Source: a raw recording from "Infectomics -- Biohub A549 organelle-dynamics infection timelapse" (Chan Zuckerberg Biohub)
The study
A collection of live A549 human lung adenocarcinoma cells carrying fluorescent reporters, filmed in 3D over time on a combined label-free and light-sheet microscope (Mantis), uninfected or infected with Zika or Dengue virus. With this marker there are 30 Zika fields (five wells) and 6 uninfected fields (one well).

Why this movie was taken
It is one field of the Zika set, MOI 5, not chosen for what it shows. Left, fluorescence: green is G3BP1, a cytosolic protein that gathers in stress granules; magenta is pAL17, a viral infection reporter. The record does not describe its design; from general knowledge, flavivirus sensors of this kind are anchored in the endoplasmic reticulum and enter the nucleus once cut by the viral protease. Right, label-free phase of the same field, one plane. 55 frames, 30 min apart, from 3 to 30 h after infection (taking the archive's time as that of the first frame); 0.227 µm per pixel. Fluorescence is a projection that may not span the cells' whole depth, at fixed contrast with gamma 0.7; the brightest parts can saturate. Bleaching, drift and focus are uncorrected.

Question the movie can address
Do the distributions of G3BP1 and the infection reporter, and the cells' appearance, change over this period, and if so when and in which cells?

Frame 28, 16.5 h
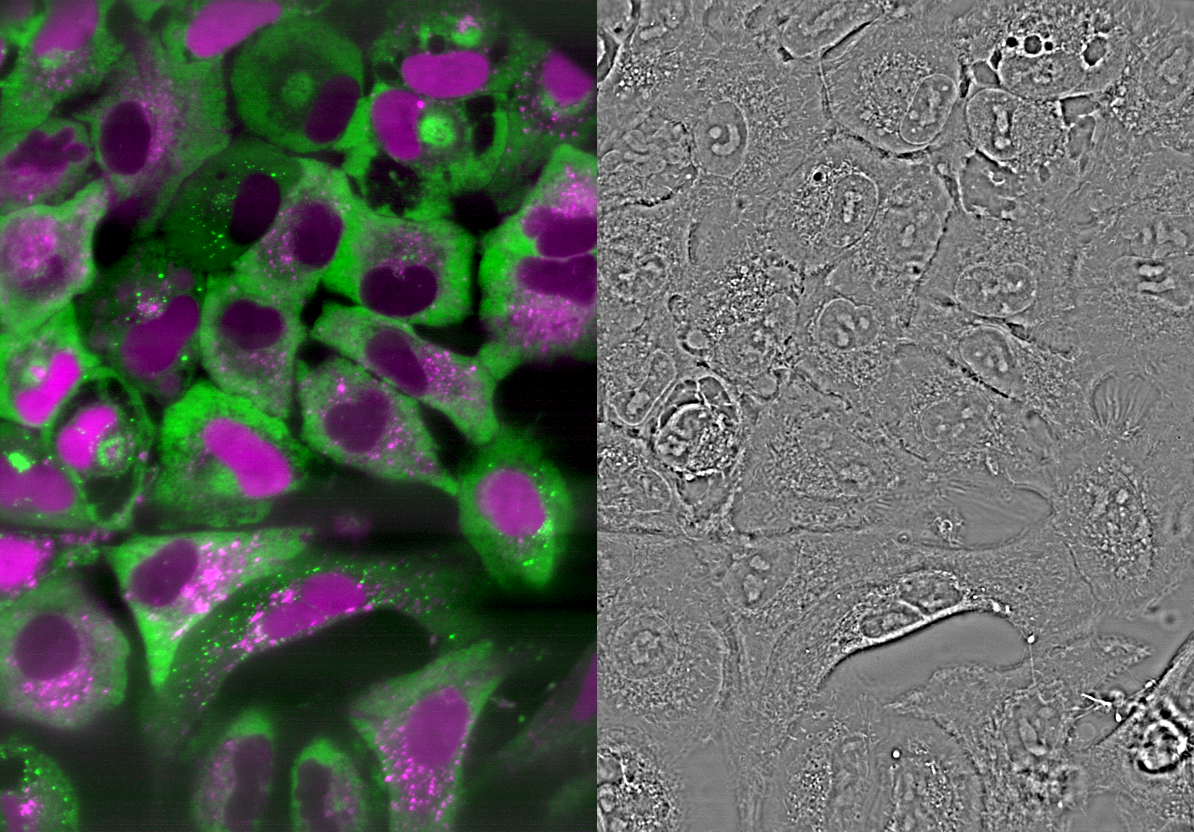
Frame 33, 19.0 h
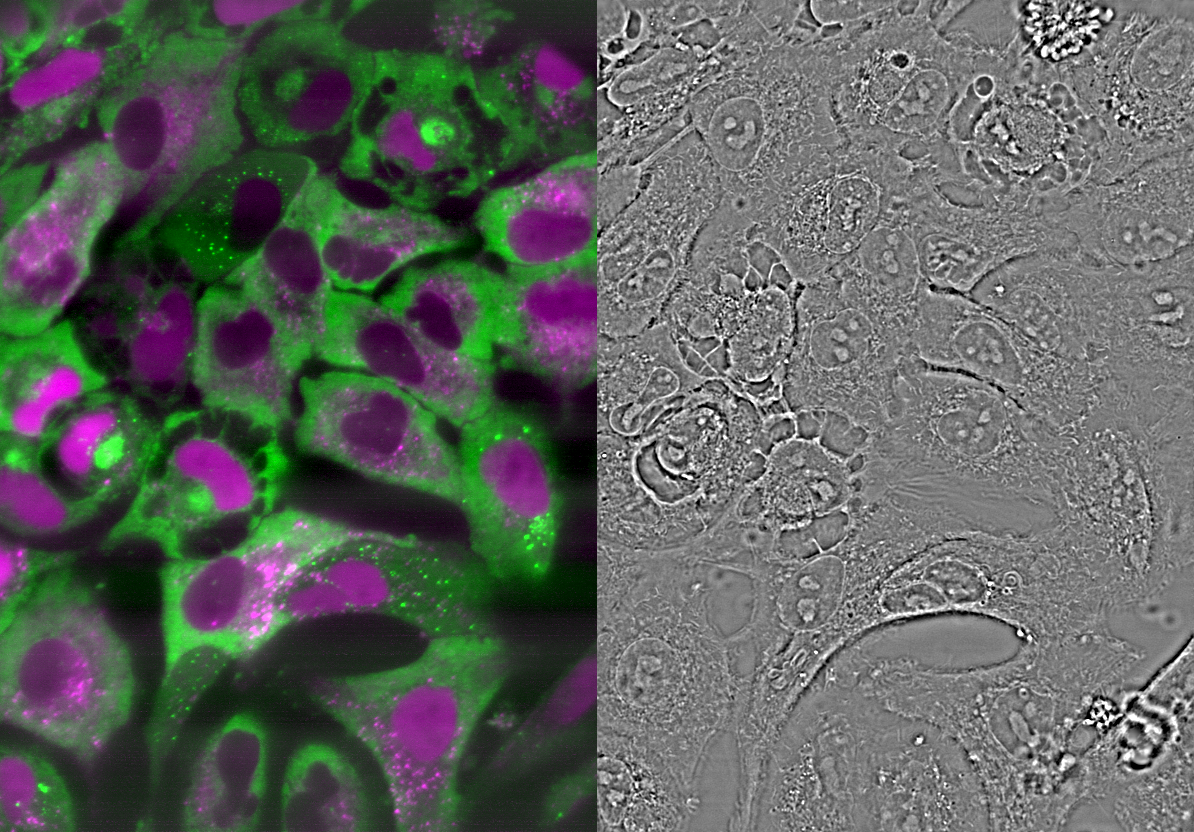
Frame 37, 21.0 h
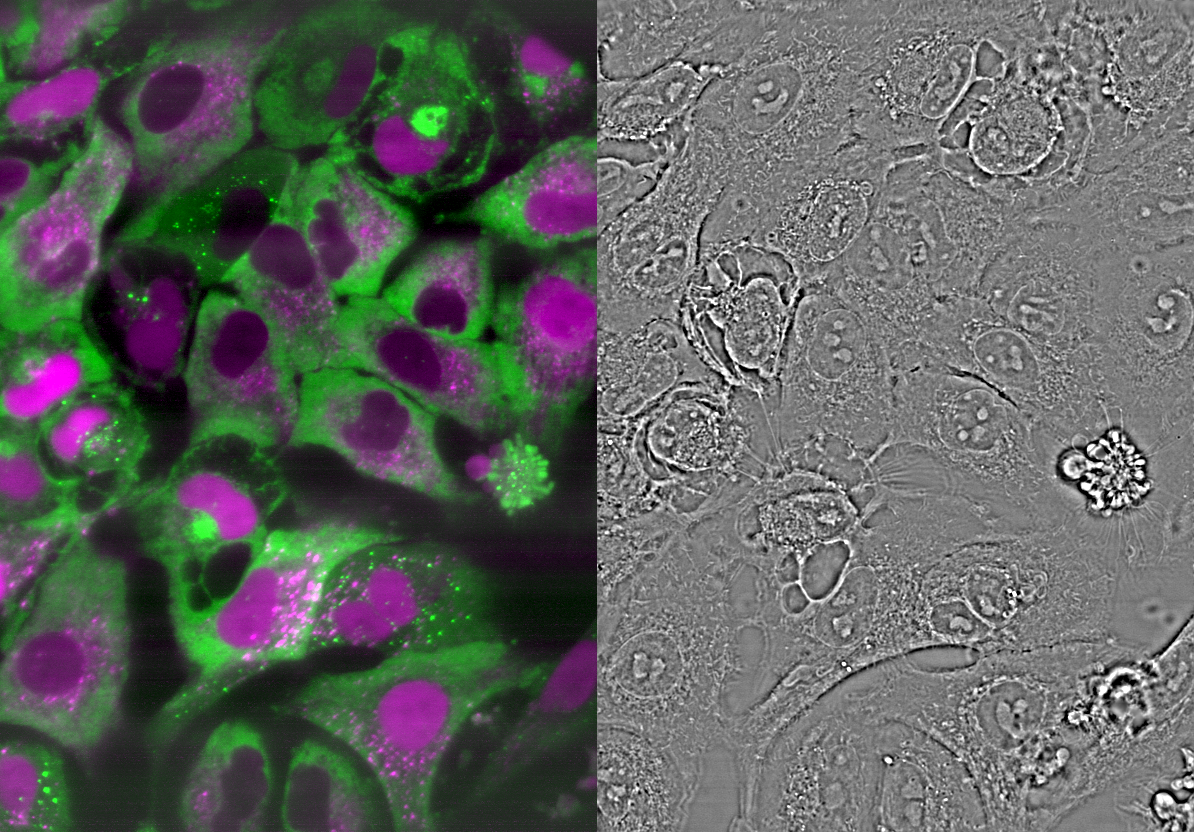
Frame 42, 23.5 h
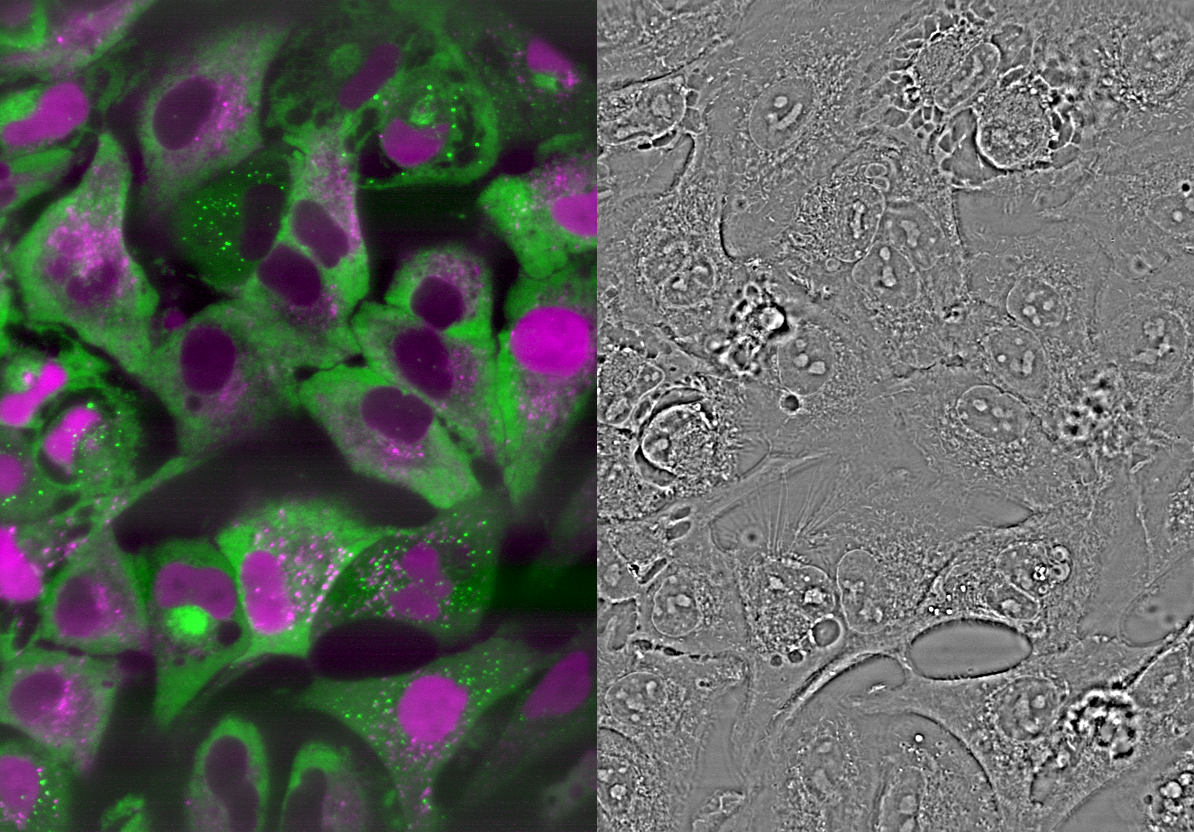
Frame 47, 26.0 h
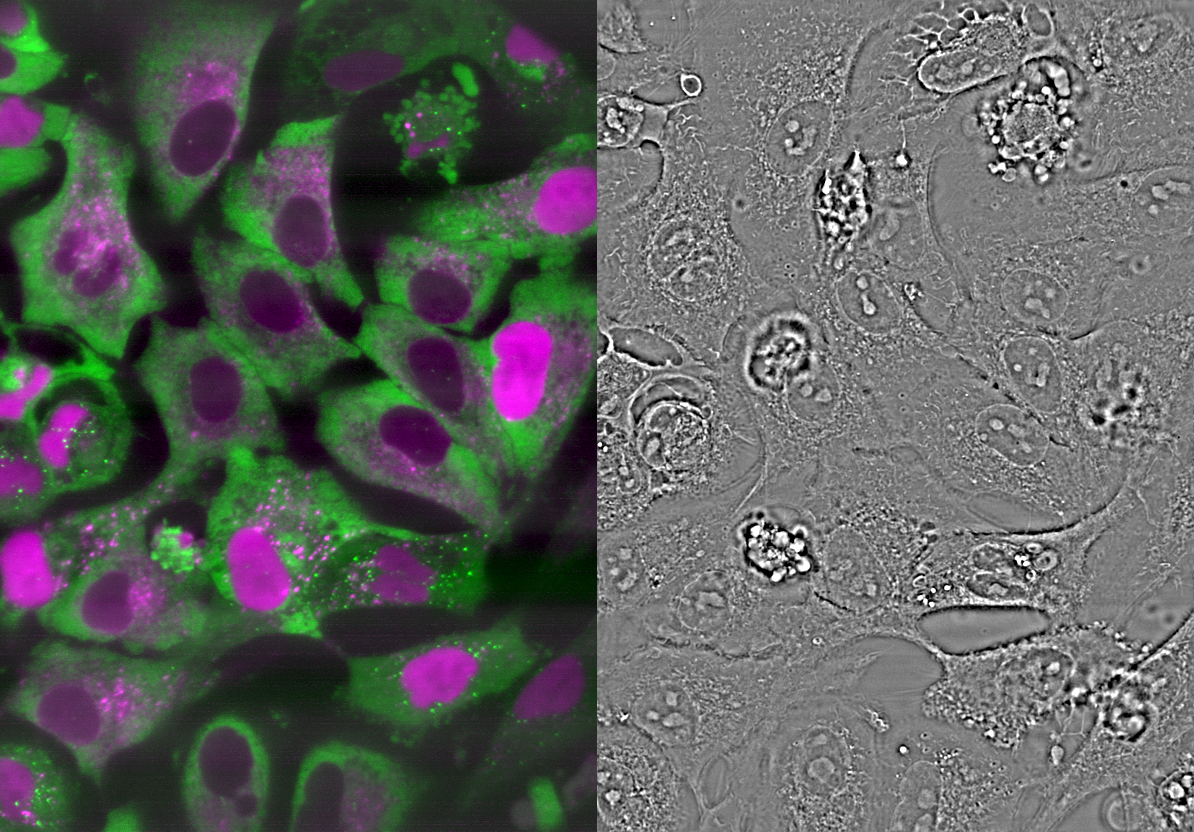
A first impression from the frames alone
G3BP1 patch breaks up as scattered G3BP1 granules appear in the same cell. In two cells the compact perinuclear G3BP1 patch fades (left cluster from about 19.5-20 h, upper right from about 21.5 h) while scattered puncta become prominent, having been few or absent while the patch was compact. Both lie in cells with filled nuclei. This suggests, as inference, that the patch holds G3BP1 away from stress granules and releases it, perhaps with exposed viral RNA, when the compartment fails. In other work flaviviruses redirect G3BP1 and suppress granules; a visible handover within one living cell would be informative. The upper-right cell blebs about 4 h later, while the left-cluster cell survives to 30 h. The dim left-cluster cell shows granules and a small patch together, so exclusion is not strict.

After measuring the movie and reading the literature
G3BP1 patch empties and refills in one cell
In 3 of 14 hand-picked Zika-exposed cells a bright patch of the stress protein G3BP1 beside the nucleus lost more than half its signal between two pictures 30 minutes apart, and in one of them it emptied and refilled twice; small granules elsewhere in the cell increased with patch loss in only some cells, and the cause is untested.

What cannot be shown here comes first. There is no marker for viral RNA or stress granules, no 3D stack and no perturbation, so the identity of the patch and granules and the cause of the change are untested. The test of whether granules rise after patch loss was not significant (10 drops, p = 0.055).

Many cells in this Zika-exposed well gather G3BP1 into a bright patch beside the nucleus. None was seen in the one uninfected movie opened (15). The first reader proposed that in two cells the patch breaks up as granules appear.

In the upper-right cell this holds: patch excess falls from 0.69 to 0.16 between 21 and 22.5 h, and granules rise from 1-3 to 5-10 per frame (19), though small optical changes coincide with both steps (23, 29). In the left-cluster cell only patch loss holds. It lost about 80% of its excess in 30 minutes, but granules were already there and did not clearly increase. The first reader missed that this patch had emptied and refilled twice before (16, 19). Neighbouring patches and the nuclear reporter were steady at those frames (23), so a general focus change is unlikely.

I tracked 14 hand-picked cells in five Zika movies. A one-step loss of more than half occurred in 3, one of them (D5) during field-wide dimming; two more lost the patch over several frames. Full refilling of a strong patch occurred in 1. Granules rose after 5 of 9 usable drops and fell after 4. In two cells granules came first and faded as the patch filled (19). Across 12 cells granules were more frequent in low-patch frames in 9, but this depends on threshold (p 0.008 to 0.42; 29).

The lost signal is mostly not accounted for. Granules changed by -20 to +60 units against 216-636 lost; the surrounding ring brightened substantially in O4b, partly in B, and dimmed in O2c (29). A projection that misses part of the cell could give this, and remains a serious rival. The phase texture beneath the patch persisted in three cells (23), and the repeated refilling argues against permanent failure of a compartment. Blebbing or rounding followed 2-4 h after loss in 4 of 5 cells, but three other cells died with the patch intact.

The nearest paper opened, PMC6613768 (24, 31), places G3BP1 at Zika replication complexes in fixed cells. Oscillating granules are reported for HCV and sporadically for dengue (35, 36). I did not find the patch emptying and refilling in a living cell reported, after a limited search; the key HCV paper could not be opened (38). The 3D stacks and automatic selection over all 30 fields would test this.

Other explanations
1. Depth or focus change in a projection that may not span the cell, with or without movement of the patch (about 20%). For: disc total falls in all five cells and stays low in four (29); B and C dip together at 37->38; the field dims and blurs at O2c's drop and B's second step. Against: at A's drops other patches and the nucleus are steady, and fine sharp dots remain inside the old patch. Needs the 3D stack.
2. Granules draw G3BP1 out of the patch (about 20%). For: D, O3b and O4a order or timing; oscillating granules known in HCV. Against: granules gain only -20 to +60 units against 216-636 lost (29); A and O2c lose the patch without a rise.
3. Compartment failure releases G3BP1, the first reader's reading (about 12%). For: blebbing or rounding 2-4 h after loss in 4 of 5 cells (B, O4a, O4b, O2c; 2, 18, 19). Against: A refills twice and survives to 30 h; phase area persists; O3a, O3b and O2a die with the patch intact.
4. Bleaching or saturation (<3%): losses abrupt and cell-specific; saturation understates them.
5. Dots are patch fragments: cannot be separated inside the old patch, which is excluded from the count; less likely for peripheral dots in B and O4b.

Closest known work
Nearest opened: PMC6613768 (24, 31): fixed Huh7 cells; G3BP1 colocalises with dsRNA and sediments with Zika replication complexes; about 10% of infected cells have granules; proposes sequestration. Same: G3BP1 gathered in infected cells, few granules. Left as new: a strong patch emptying and refilling in one living cell, and one-step loss in three.
PMC5531678 (opened, 32): Zika blocks arsenite-induced granules, TIAR gathers at perinuclear RNA sites; fixed cells; cites JEV capsid/Caprin-1 holding G3BP1 perinuclear, and HCV oscillating granules.
PMC5225315 (opened, 35): cites few, sporadically oscillating granules in dengue-infected Huh7. Same: intermittent granules in a flavivirus. Differs: no patch.
PMC3873964 (HCV oscillating granules): could not be opened (38); known only through PMC4996823 (opened, 36).
PMC10830107 (opened, 25): G3BP1-dependent viral RNA condensation correlates with disrupted replication organelles; not a spontaneous event followed in one cell.
PMC12282152 (opened, 39): arterivirus recruits G3BP1 to replication sites, no true granules; I saw no live series in the passages read.
PMC13497286 (opened, 30): live G3BP1-GFP in MHV and SFV infection; granules form and dissolve; no flavivirus series or patch exchange in the passages read.

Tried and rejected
Low granule thresholds (0.045-0.06) pick up cytoplasmic texture and show no difference (17, 29); at 0.10 random spots in the uninfected movie gave mean 0.76, 90th percentile 2, maximum 10 (19). The threshold was chosen during analysis, so its p values are exploratory. C's last drop (40->41) is set aside: the track lies about 30 px from the still-bright patch at frame 43 (10, 16); the permutation test (p = 0.055) was not rerun without it. A field-wide event was rejected for A (drops fall in different frames from other cells), not for the B/C dip at 38 or for O2c. My first reading, that most lost G3BP1 goes to the cytosol, is withdrawn: only O4b supports it. Duplicate or spliced frames were not specifically tested.

